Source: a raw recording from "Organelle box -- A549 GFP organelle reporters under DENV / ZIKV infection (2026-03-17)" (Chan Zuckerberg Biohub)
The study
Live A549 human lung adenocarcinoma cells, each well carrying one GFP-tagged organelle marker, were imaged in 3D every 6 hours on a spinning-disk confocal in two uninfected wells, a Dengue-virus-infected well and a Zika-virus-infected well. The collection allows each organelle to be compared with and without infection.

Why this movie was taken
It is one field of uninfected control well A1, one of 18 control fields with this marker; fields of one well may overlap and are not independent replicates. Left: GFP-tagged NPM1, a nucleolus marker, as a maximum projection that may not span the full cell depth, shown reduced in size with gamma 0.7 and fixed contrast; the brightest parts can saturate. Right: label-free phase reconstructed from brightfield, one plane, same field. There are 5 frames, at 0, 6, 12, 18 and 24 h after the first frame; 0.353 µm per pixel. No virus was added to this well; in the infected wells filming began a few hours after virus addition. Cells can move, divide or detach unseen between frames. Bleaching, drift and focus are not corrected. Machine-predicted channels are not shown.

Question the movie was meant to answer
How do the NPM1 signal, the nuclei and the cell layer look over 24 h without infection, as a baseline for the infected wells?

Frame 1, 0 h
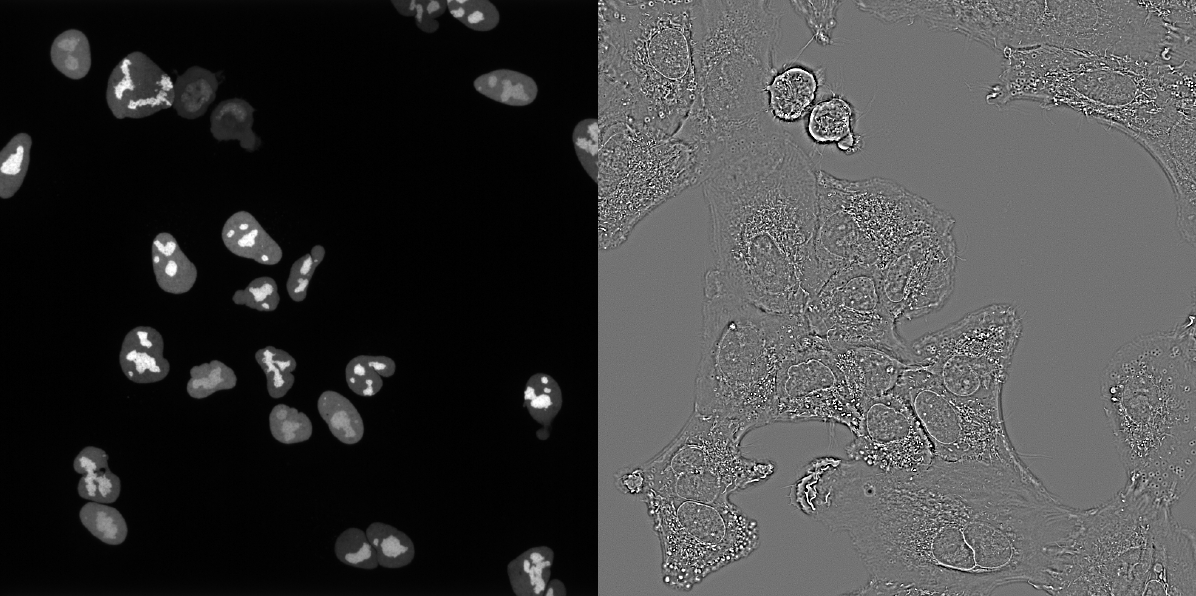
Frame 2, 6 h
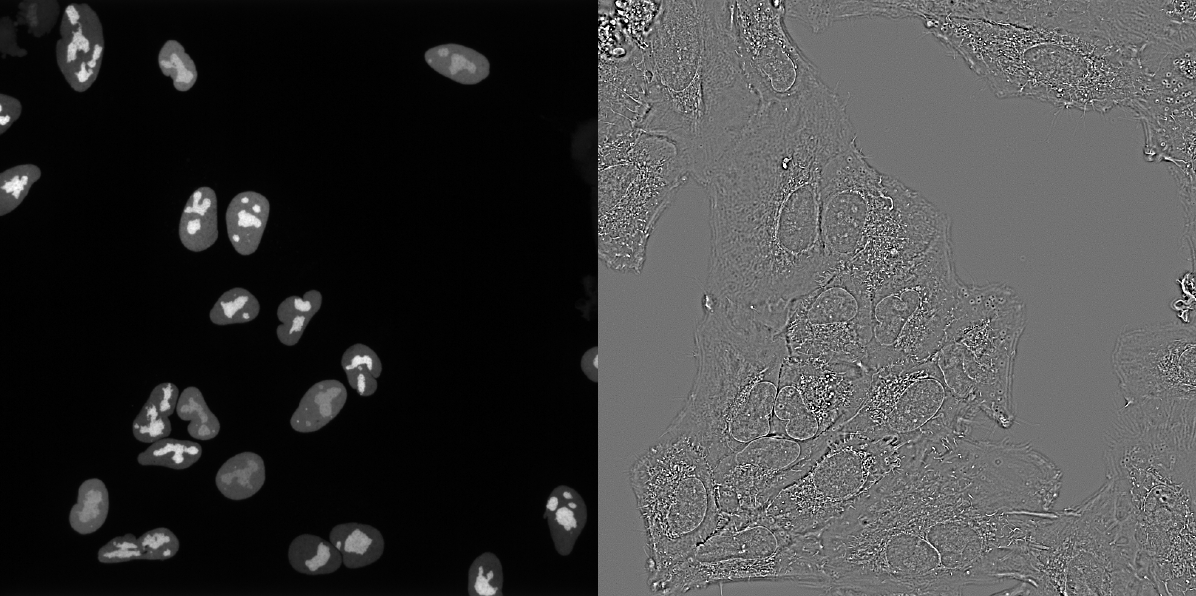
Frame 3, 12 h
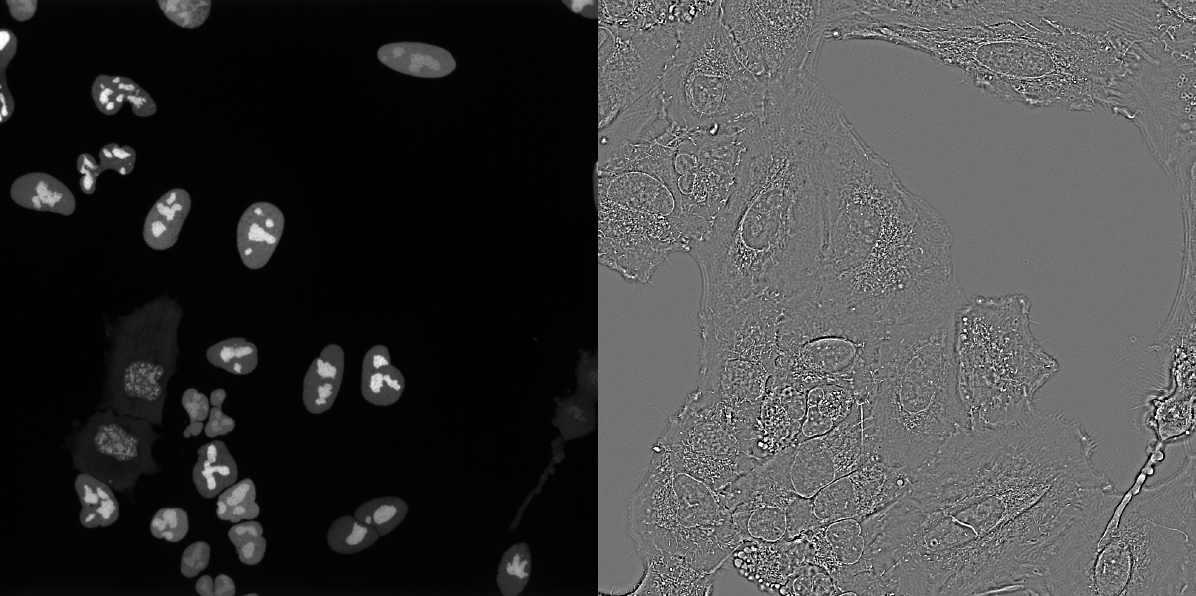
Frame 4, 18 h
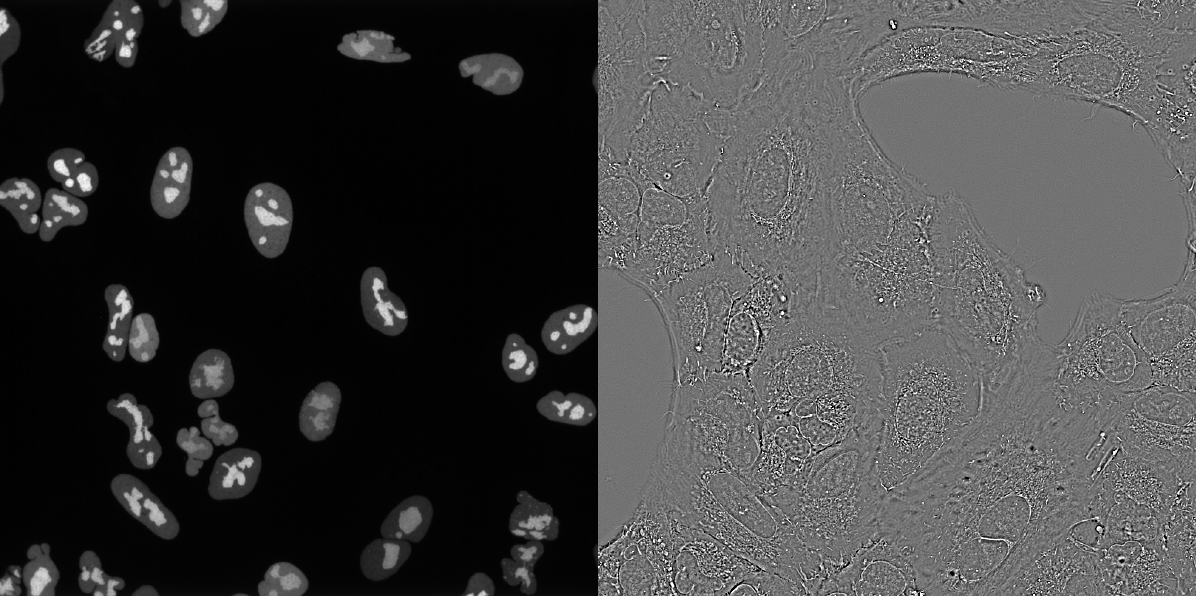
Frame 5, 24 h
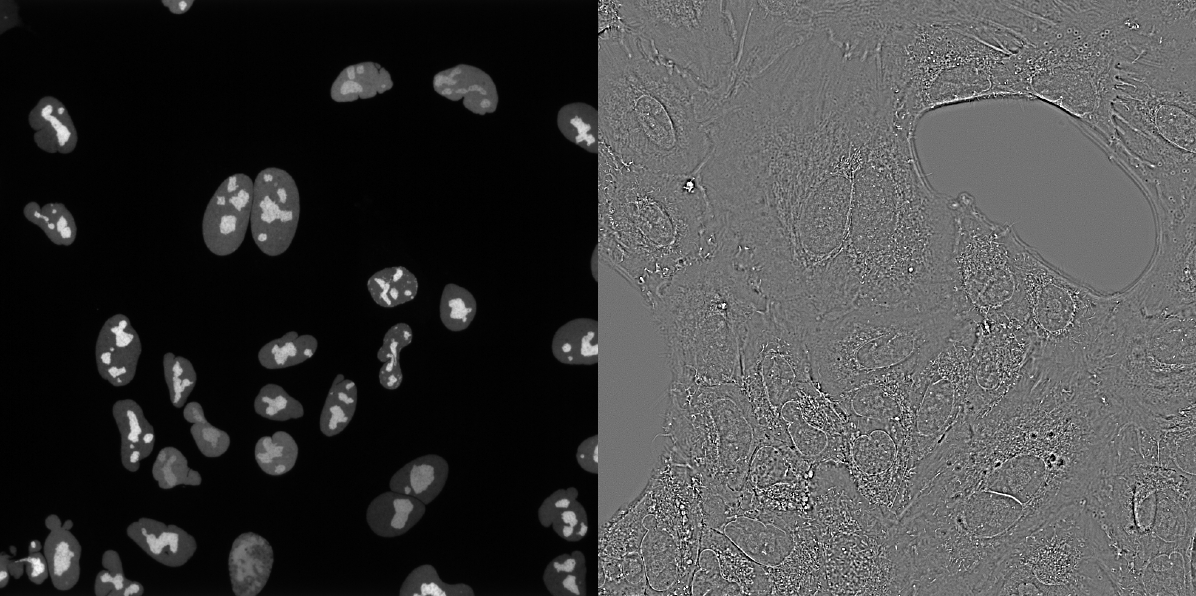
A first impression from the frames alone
Weak nucleolar enrichment looks like a different NPM1 partitioning state, not just low tag expression. Seen: at 0 and 6 h several nuclei with dim, soft-edged nucleoli have a nucleoplasm as bright as, or brighter than, that of neighbours with sharp, bright nucleoli. One such oval nucleus at 0 h, and a probable match at 6 h, also carries tiny NPM1 puncta outside the nucleoli. Known: NPM1 partitions between the granular component and nucleoplasm, and lower rRNA output or altered phosphorylation can shift that balance. Inference: low expression alone should dim both pools, so these cells may hold NPM1 in a stable, less condensed state. Because it looks like mild nucleolar stress without virus, it matters as a confounder in infected wells. Saturation and gamma compress the contrast, so raw data are needed.

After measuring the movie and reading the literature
Two NPM1 partition classes in one reporter line
In uninfected lung cancer cells carrying a GFP-tagged nucleolar protein, 6 of 20 measured nuclei at the first time point held only about 1.8 times more of it in nucleoli than in the surrounding nucleoplasm, against more than three times in the other 14, and low tag expression does not explain it; the cause is untested, but a mixed reporter population is more likely than stress.

NPM1 sits in the outer layer of the nucleolus and exchanges with the nucleoplasm. The first reader saw nuclei whose nucleoli are dim although their nucleoplasm is bright. What cannot be tested comes first: there is no genotype, endogenous NPM1 stain, rRNA label, FRAP or raw stack, so the cause is open.

The pattern itself is clear. After undoing the display gamma, 6 of 20 main-field nuclei at 0 h have a nucleolus/nucleoplasm ratio K of at most 1.93 and the other 14 at least 3.24; all 6 have brighter nucleoplasm than the typical high nucleus. Over five frames, 26 of 96 nucleus-frames are low, and two components fit far better than one. The low class averages about 15% less GFP, but in 103 nucleus-frames matched for total GFP the groups still do not overlap (30 low, K 1.57-2.05; 73 high, 2.57-6.64). Truly dim nuclei keep K near 5. Saturation is rare. Maximum projection is not expected to lower nucleoli and raise nucleoplasm together in side-by-side cells, but only raw stacks would settle it. Two details were wrong: low-class edges are sharp and small spots occur in both classes.

The reader's "different partitioning state" is therefore supported as a description; "stable", "less condensed" and "mild nucleolar stress" are not. Nucleoli fill the same share of nuclear area. Persistence is mixed: 10 of 18 linked low nuclei stayed low over 6 h, against 7 of 154 high nuclei that turned low. Many switches are visible linking errors, but some look real, including low K before division. Low cells cluster in 3 of 15 field-frames. The class is clear in two wells, A1 and D1, sparse in one B1 field and one Dengue field, and nearly absent in another B1 field.

I infer a mixed reporter population, a minority carrying a different tagged NPM1 or a different tagged-to-untagged ratio (about 55%). Edited tag pools are known to contain mutated tags and indels (PMC11037917), and NPM1 enrichment depends on specific domains (PMC4786410). A physiological state (20%) or cell-cycle transient (15%) remains possible.

The practical point does not depend on the cause: average nucleolar NPM1 ratios will shift with the share of low-K cells in a field (38/116 nucleus-frames in ZIKV_4, 1/79 in B1_8), so infected and control cells should be classified before comparison. Ten searches found no report of two such classes in A549.

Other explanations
1. Physiological low-partition state (rRNA output, NPM1 modification, nucleolar composition): about 20%. For: K differs at matched GFP; some cells seem to move between classes. Against: normal nucleolar area share, near-empty gap, uneven spread between fields.
2. Cell cycle or a slow transient: about 15%. For: real transient low K before and after mitosis; 8 of 18 low links do not stay low; low nuclei are slightly smaller. Against: the isolated top-right nucleus is smooth-edged and low at 0, 6 and 12 h (K 1.8, 1.8, 1.5); 10 of 18 links stay low.
3. Nucleolar stress: about 5%. For: stress moves NPM1 to the nucleoplasm (PMC5133708). Against: nucleoli are not shrunken or rounded; no treatment.
4. Low tag expression, saturation, gamma, focus or projection: about 5%. For: the low class averages about 15% less GFP. Against: the matched-GFP test, K about 5 in dim nuclei, nucleoplasm raised while nucleolus is lowered, sharp edges, high and low nuclei side by side. A maximum projection could change K if nucleoli lay outside the imaged depth; raw stacks are needed to exclude that fully.

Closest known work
Nearest: PMC11037917 (opened): edited split-mNeonGreen iPSC populations and clones contain correct, mutated and indel alleles; the authors advise clonal isolation. Same: mixed tagged alleles in one culture. Differs: iPSCs, no NPM1 partition classes in the passages read. Left as new: a measured two-class NPM1 partition in this A549 dataset.
PMC4786410 (opened): nucleolar NPM1 needs its oligomerisation and nucleic-acid-binding domains; earlier reports of tail-less NPM1 in nucleoli are confounded by mixing with endogenous NPM1. Same: composition sets enrichment. Differs: engineered constructs.
PMC5133708 (opened): stress disperses NPM1 through C275 oxidation, with EGFP-NPM1 nucleolar intensity falling within minutes. Same direction; differs: acute and induced.
PMC8289413 (opened): models and replots Riback 2020 (not opened), where nucleoplasmic NPM1 rises with total NPM1. Differs: continuous in expression, not two classes at matched GFP.
PMC5838202 (opened): nucleoplasmic and nucleolar NPM1 complexes in HeLa; describes NPM1.3 and NPM1c. Bulk, not cell classes.
PMC5707013 (abstract only): splice variant R2 lacks the nucleolar localisation domain.

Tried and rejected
Edge softness as a mark of the class: rejected. Puncta as its special mark: not established; the spot threshold scales with nucleoplasm and can count tiny nucleoli. Stable class membership: only 10 of 18 low links stayed low, with linking errors visible. Clonal clustering: 3 of 15 field-frames; the pooled p in a check repeats cells and is not relied on. Top-right low nucleus as a proven division: not accepted, because the later two nuclei hold about 1.7 times the earlier GFP. Phase as independent nucleolar readout: not readable in either class. Infection as the cause: rejected, since uninfected A1 has the class and ZIKV_4 has it in its first frame. Two script runs stopped on a formatting error after their main tables and the missing parts were rerun.

